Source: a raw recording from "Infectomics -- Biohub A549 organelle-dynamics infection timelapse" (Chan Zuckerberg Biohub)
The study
Live A549 human lung adenocarcinoma cells carrying a fluorescent organelle reporter are filmed on Mantis, a label-free and light-sheet microscope, under three conditions: uninfected, Zika virus or dengue virus.

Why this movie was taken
It is one of 12 dengue fields (MOI 5; wells B2 and C4), here well C4, in a collection that follows organelles during infection; it was not chosen for what it shows. Top panel: fluorescence, green = SEC61B (endoplasmic reticulum), magenta = mCherry viral infection sensor. From general knowledge, not the record, such sensors are anchored in the endoplasmic reticulum and move into the nucleus once cut by the viral protease. Bottom panel: label-free phase of the same field, one plane. 50 frames, 30 min apart, from 4 h to 28.5 h after infection (taking the archive's 'hours post perturbation' as the first frame); 0.170 µm per pixel. Frames 43-44 are empty in the archive and shown black. The fluorescence is a projection that may not span the cells' whole depth, shown at gamma 0.7 with fixed contrast; the brightest parts can saturate. Bleaching, drift and focus are not corrected. Other fields of this well may overlap.

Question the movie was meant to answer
Do the endoplasmic reticulum, the sensor's location and the cells' shape change over this period after dengue virus is added, and if so, when and in which cells?

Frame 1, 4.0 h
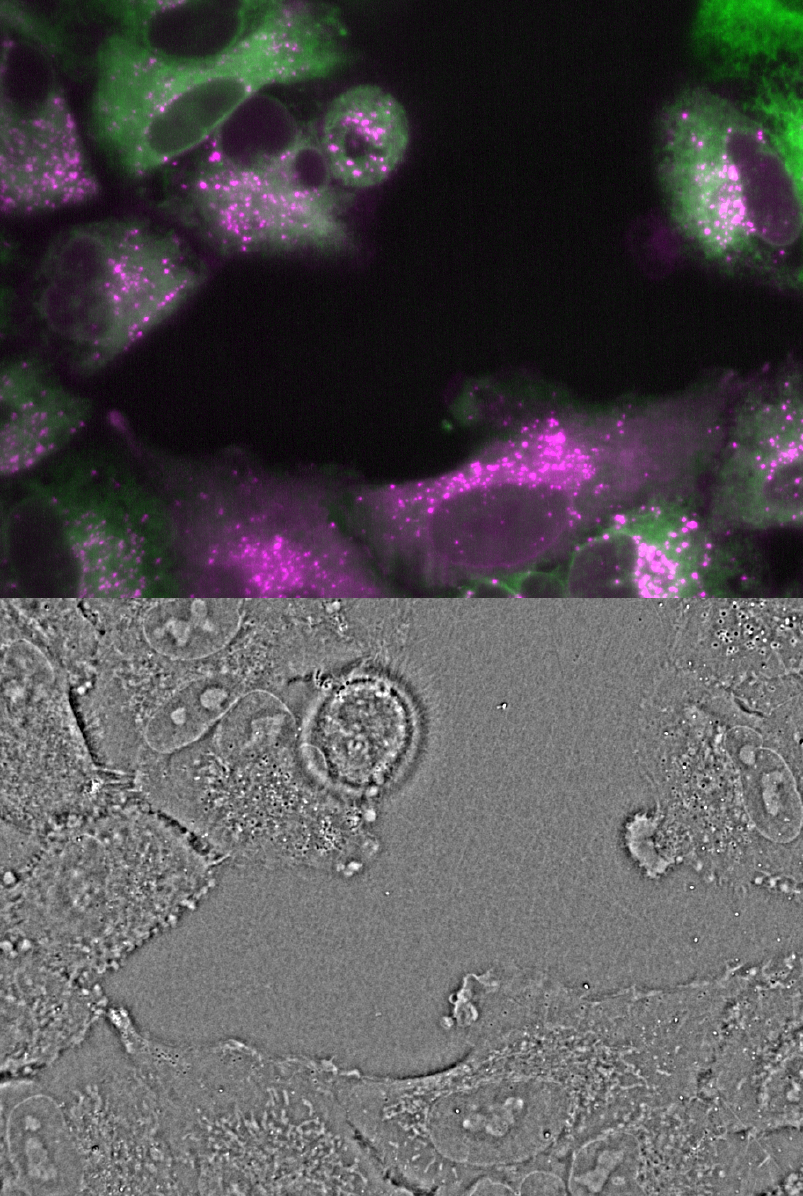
These A549 lung epithelial cells depend on a continuous endoplasmic reticulum (ER), which wraps the nucleus and spreads through the cytoplasm. Its SEC61 channel threads new proteins into or across the membrane, and SEC61B reports its layout. Dengue virus exploits this organelle: in other work, its RNA is translated there as one polyprotein, cut partly by the viral NS2B-NS3 protease, and copied in pockets of remodelled ER membrane. The sensor tests for that protease, since cleavage should release mCherry into the nucleus.

At 4 h, any infecting virus is probably still completing entry and early translation, and no cell shows clear nuclear sensor accumulation. Nuclei remain darker than the surrounding cytoplasm; their faint haze may come from overlying cytoplasm. Much mCherry sits in puncta clustered beside nuclei, probably lysosomes or related compartments holding degradation-resistant mCherry, so puncta alone do not indicate infection. SEC61B outlines some nuclei and fills the cytoplasm, but its level varies widely between cells, so each cell must be its own baseline.

Most cells are spread, with intact nuclei and distinct nucleoli, and some ruffle their membranes into the cell-free gap. One cell has rounded up, either for mitosis or through detachment or stress; this frame cannot decide.

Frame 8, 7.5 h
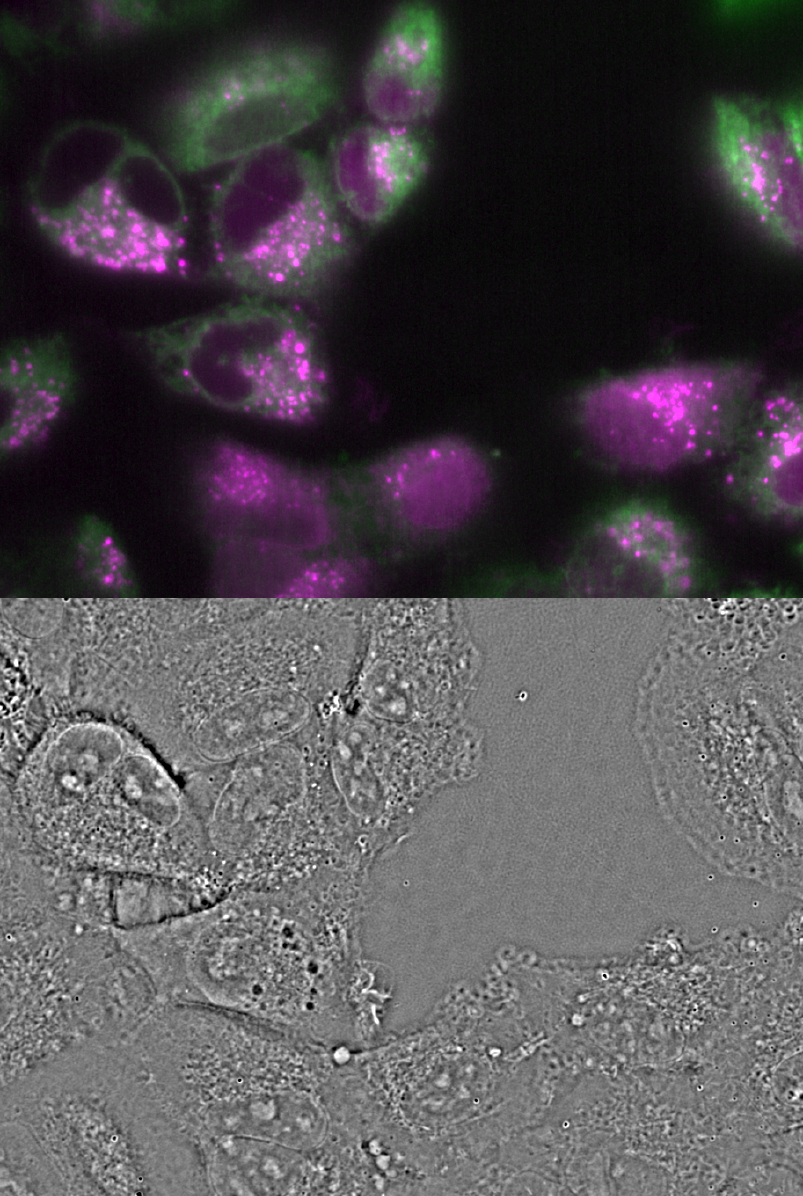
The rounded cell at 4 h was in mitosis: two daughters replace it by 4.5 h, then respread with new nuclei. Two mCherry-rich cells bordering the gap follow. One splits into a pair of rounded, blebbing bodies at 5.5 h that respread by 6 h. Its larger neighbour retracts by 6 h, losing the sharp nuclear rim it had at 5 h, separates into two daughters by 6.5 h, and these flatten again by 7-7.5 h. The cells still have a working division cycle, so these shape changes are not evidence of viral damage.

The first and last pairs of daughters now carry diffuse mCherry over their nuclei, clearest in the youngest pair. Open mitosis removes the barrier between cytoplasm and nucleus, so re-forming nuclei could capture soluble mCherry already in the mother. In uninfected wells of this experiment, however, daughters rebuild dark nuclei, so mixing alone is a weak explanation. Viral cleavage is plausible: in other work, a similar sensor began entering nuclei about 8 h after dengue infection (PMC9640912). Soft focus over thick, newly divided cells still makes "nuclear" uncertain, so persistence will be a better test.

Puncta pass to both daughters, and SEC61B still rims several undivided nuclei without clear ER collapse. One cell at the left contains two nuclei, probably from an earlier failed cytokinesis.

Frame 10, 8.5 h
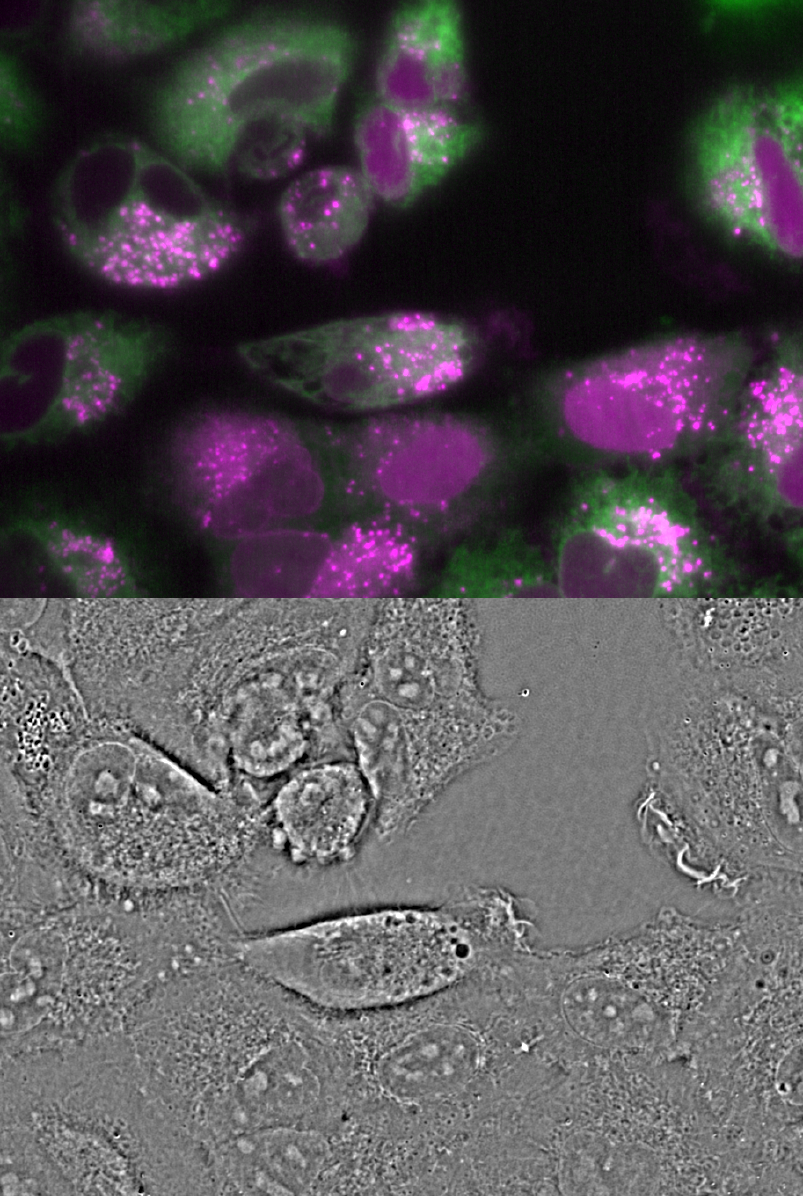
Two neighbouring cells rapidly withdraw from the monolayer, leaving thin retraction fibres. The one beside the binucleate cell still has an intact nucleus at 7.5 h. By 8 h its nuclear outline is gone and SEC61B is thrown into folds around dark spaces; by 8.5 h two compact, lumpy bodies of similar size lie in its place. Fast division fits best, since ER reorganises in mitosis and daughters often bleb during cytokinesis, but apoptotic fragmentation is possible. Respreading with new nuclei would settle it.

The second cell stays spindle-shaped rather than dividing. Its visible nuclear area is smaller and irregular, and its ER is stretched around dark voids, probably vacuoles. Stress is plausible, but the virus is not shown to be the cause.

Several spread cells now show mCherry evenly filling sharply bounded nuclei, including the recently divided cells near the gap, so overlying haze is a weaker explanation. The binucleate cell's nuclei remain dark. Sharper focus could exaggerate the apparent rise, and cleavage remains unproven.

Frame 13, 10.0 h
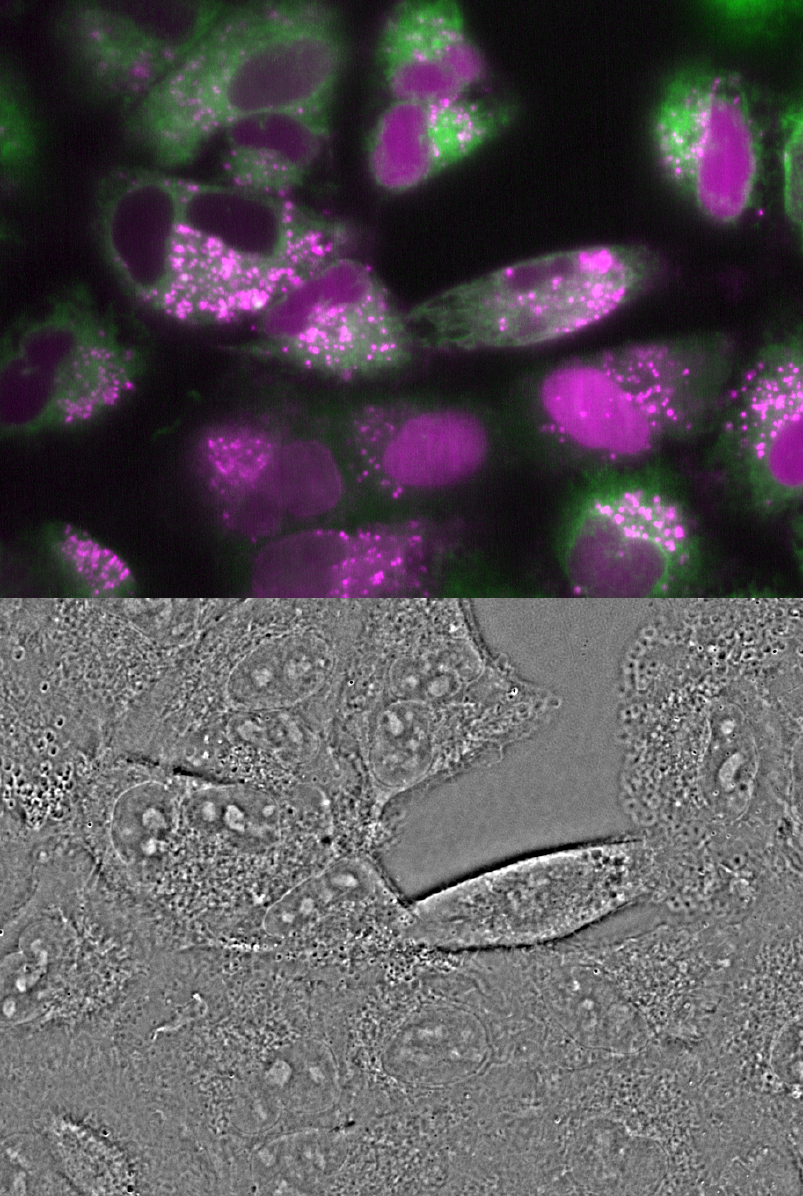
The cell beside the binucleate cell completed mitosis, and the 8.5 h alternative of apoptotic fragmentation can be dropped. Its two compact daughters flatten by 9-9.5 h, and each has a nucleus with distinct nucleoli by 10 h. The lower daughter already shows diffuse nuclear mCherry at 9 h, while its sister's nucleus stays dimmer; capture of soluble mCherry as the envelope re-forms may contribute, but daughters in uninfected wells do not fill their nuclei this way.

The spindle-shaped cell is migrating, so stress is now less likely. It moves along the gap edge, draws ER into strands along a long tail at 9-9.5 h, then largely retracts the tail. At 9.5 h SEC61B outlines an intact, mCherry-poor nucleus; some "vacuoles" were probably spaces between stretched ER strands.

In several spread cells, nuclear mCherry persists and looks stronger, while the binucleate cell's nuclei stay comparatively dark. Nuclei in uninfected wells remain dark, so this rise fits sensor cleavage in cells exposed to the virus, with each cell responding on its own timetable.

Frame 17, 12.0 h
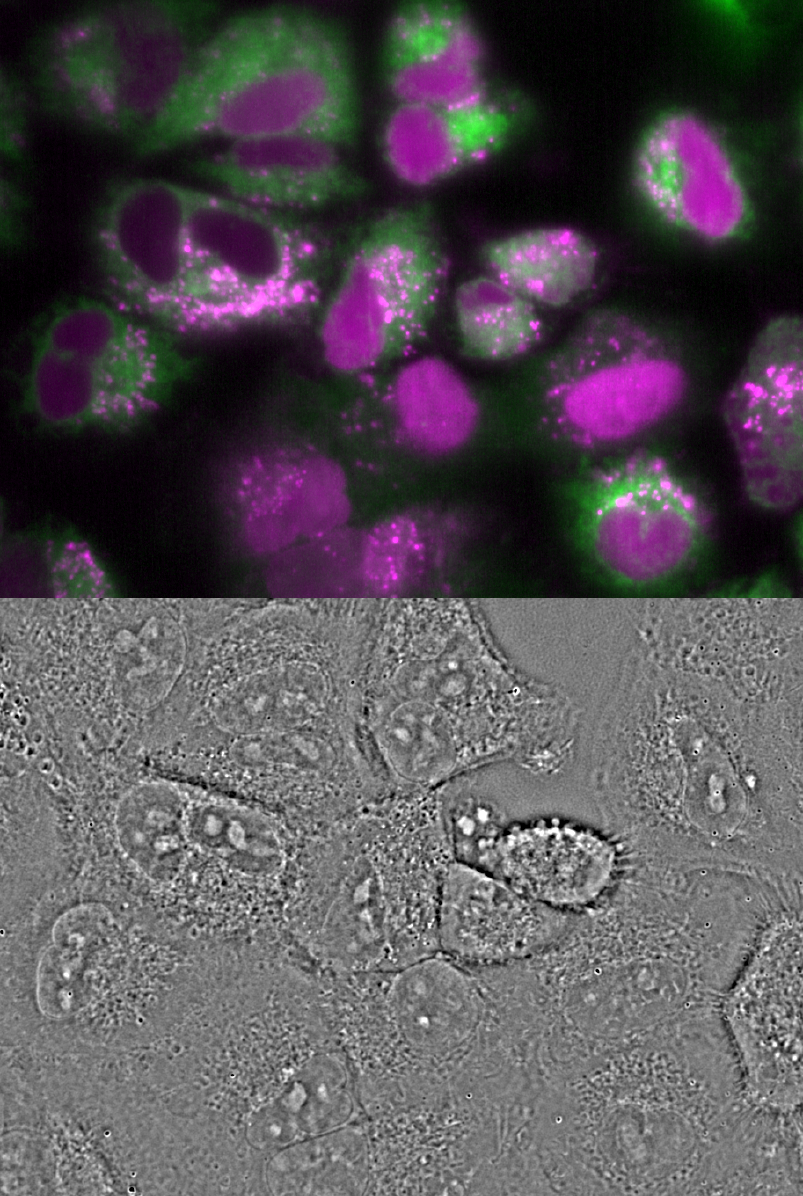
The spindle-shaped migrating cell divides, further weakening the earlier idea that it was stressed. Its nucleus is still intact at 10.5 h, but by 11 h two round daughters lie apart, with SEC61B and faint mCherry mixed throughout and no clear nuclei. Nuclear regions reappear from 11.5 h, and by 12 h the daughters are spreading against each other while one still blebs. Their nuclei stay much dimmer in mCherry than those of several neighbours, so division alone does not produce a strong nuclear signal, although import may be incomplete.

The cell at the right edge has mCherry in its nucleus at 11.5 h but loses that compartment by 12 h, as it retracts onto fine fibres and mCherry spreads around dark patches. Mitotic entry is likely; early death remains possible.

Non-dividing cells also gain nuclear mCherry, notably the upper-left cell, which fits sensor cleavage rather than mitotic mixing. The binucleate cell remains comparatively dark, and no general ER collapse is evident.

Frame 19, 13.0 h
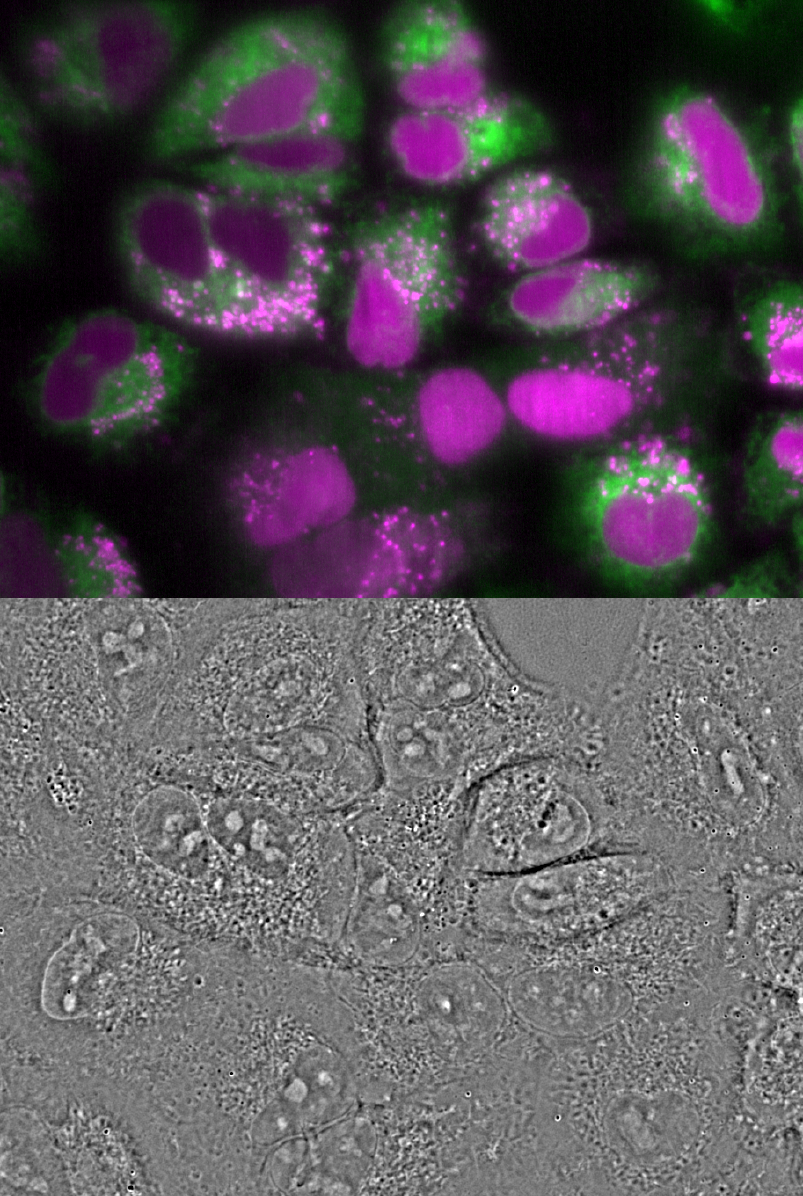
The retracting cell at the right edge was dividing, so early death can be dropped. By 12.5 h two blebbing bodies stand apart at the edge, and by 13 h both have flattened, with SEC61B around re-formed, mCherry-filled nuclei. Their mother already had nuclear mCherry, so they probably re-imported an inherited pool rather than making new cleavage product within 30 minutes.

The migrating cell's daughters also rebuild nuclei, the lower one sooner: its nucleus is sharply bounded at 12.5 h, while its sister's becomes clearly rimmed by SEC61B and enriched in mCherry only by 13 h. The nuclear signal in the lower daughter is by now about ten times that in their mother's mCherry-poor nucleus. Since daughters in uninfected wells keep dark nuclei, mitotic mixing of soluble mCherry is unlikely to explain this alone, and sensor cleavage around the time of division is the better reading.

Undivided neighbours keep strong nuclear mCherry. The binucleate cell's nuclei remain among the darkest, although they have brightened roughly three- to fourfold since 8.5 h. SEC61B still fills the cytoplasm of spread cells without general ER collapse.

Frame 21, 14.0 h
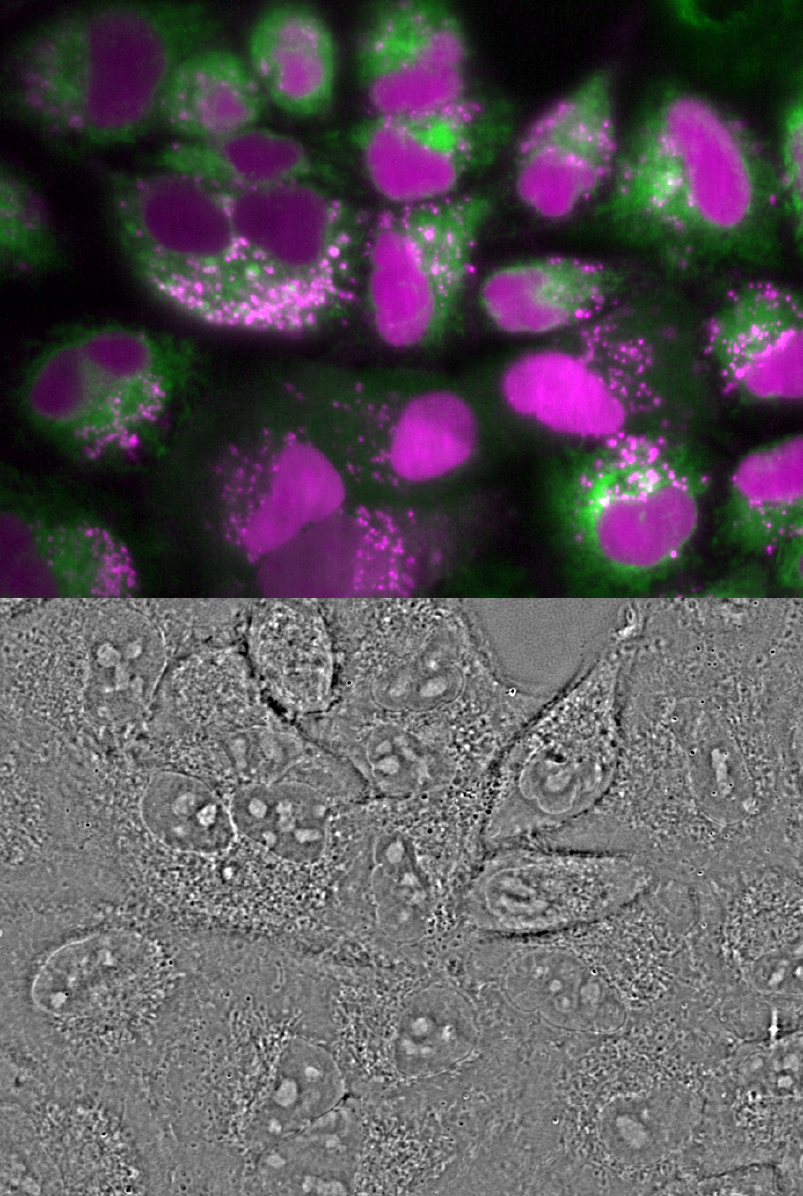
The upper-left cell, which had gained nuclear mCherry before dividing, now goes through mitosis. Its nucleus is intact at 13.0 h. By 13.5 h the cell is a sphere with mCherry and SEC61B mixed through it, except for a dark central patch that is probably the condensed chromosomes. By 14.0 h two daughters have separated and are spreading, each with mCherry concentrated in a small region that is probably its re-forming nucleus. The mother's nuclear mCherry was therefore largely soluble rather than chromosome-bound. If it came from viral cleavage, infection has not blocked division here.

The migrating cell's daughters part ways: the upper one elongates and extends a pointed process to the gap edge, while the lower stays spindle-shaped. The lower one's nuclear mCherry keeps rising well after its nucleus re-formed, so continued cleavage is plausible, though slow import or focus could contribute. The binucleate cell's nuclei remain dimmer than most but keep brightening slowly, and spread cells show no ER collapse.

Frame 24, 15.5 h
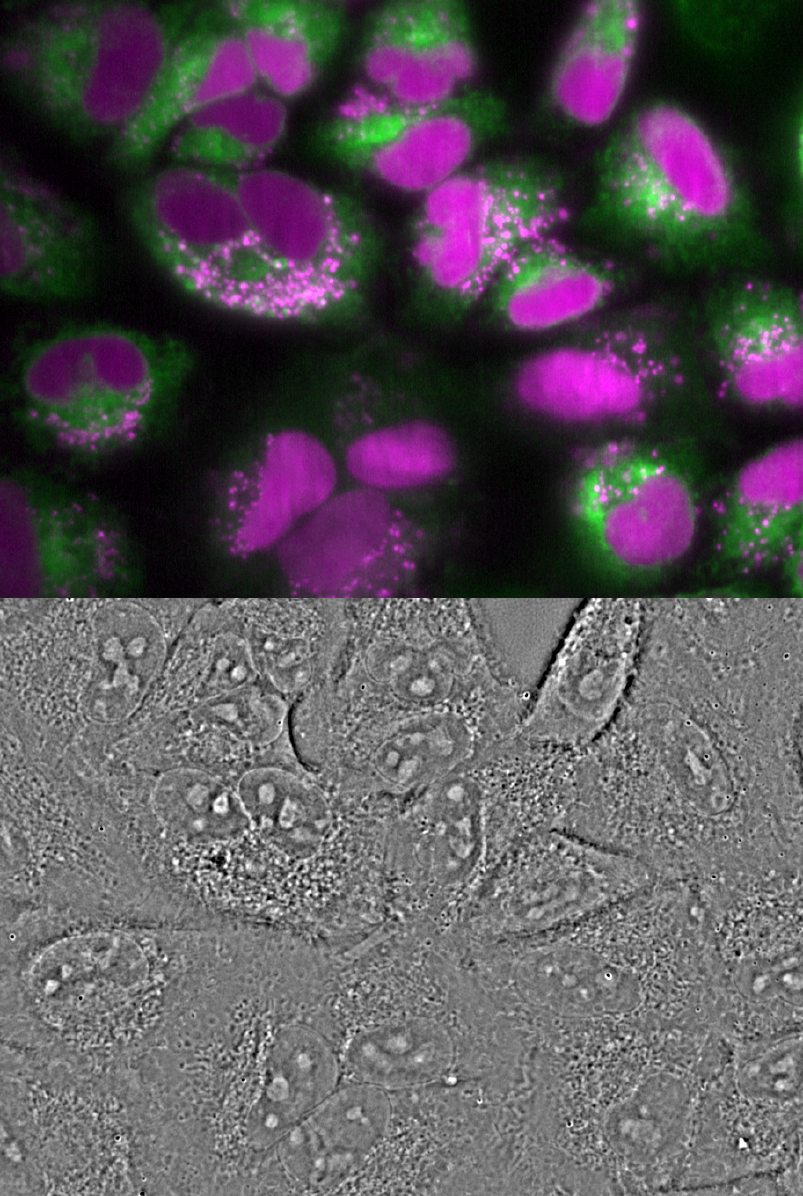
The newly divided cells return to interphase, and mCherry settles into their nuclei. The upper-left daughters have broad, mCherry-filled nuclei by 14.5 h and distinct nucleoli by 15.5 h, confirming that this cell completed mitosis despite its earlier nuclear signal. The migrating cell's daughters separate further: the upper one slides along the gap edge, while the lower flattens into a triangle. In the lower, diffuse cytoplasmic haze declines as nuclear mCherry becomes brighter and more even, with SEC61B gathered beside the nucleus. That fits continuing import of soluble mCherry, with or without fresh cleavage.

The cell beside the lower daughter, itself the lower daughter of the 8.5 h division, develops a folded, lobed nucleus by 15.0-15.5 h, and its puncta crowd alongside. Squeezing or cytoskeletal pulling is more likely than nuclear breakdown, because nucleoli and nuclear mCherry persist.

The binucleate cell's nuclei have brightened steadily since about 10 h and are now roughly five times brighter than at 8.5 h, while SEC61B over them stays low, so neither overlying ER nor a focal shift explains the rise. Slow or late cleavage is the likelier cause, though they remain dimmer than most. The cytoplasm beneath them is coarsely granular, without general ER collapse.

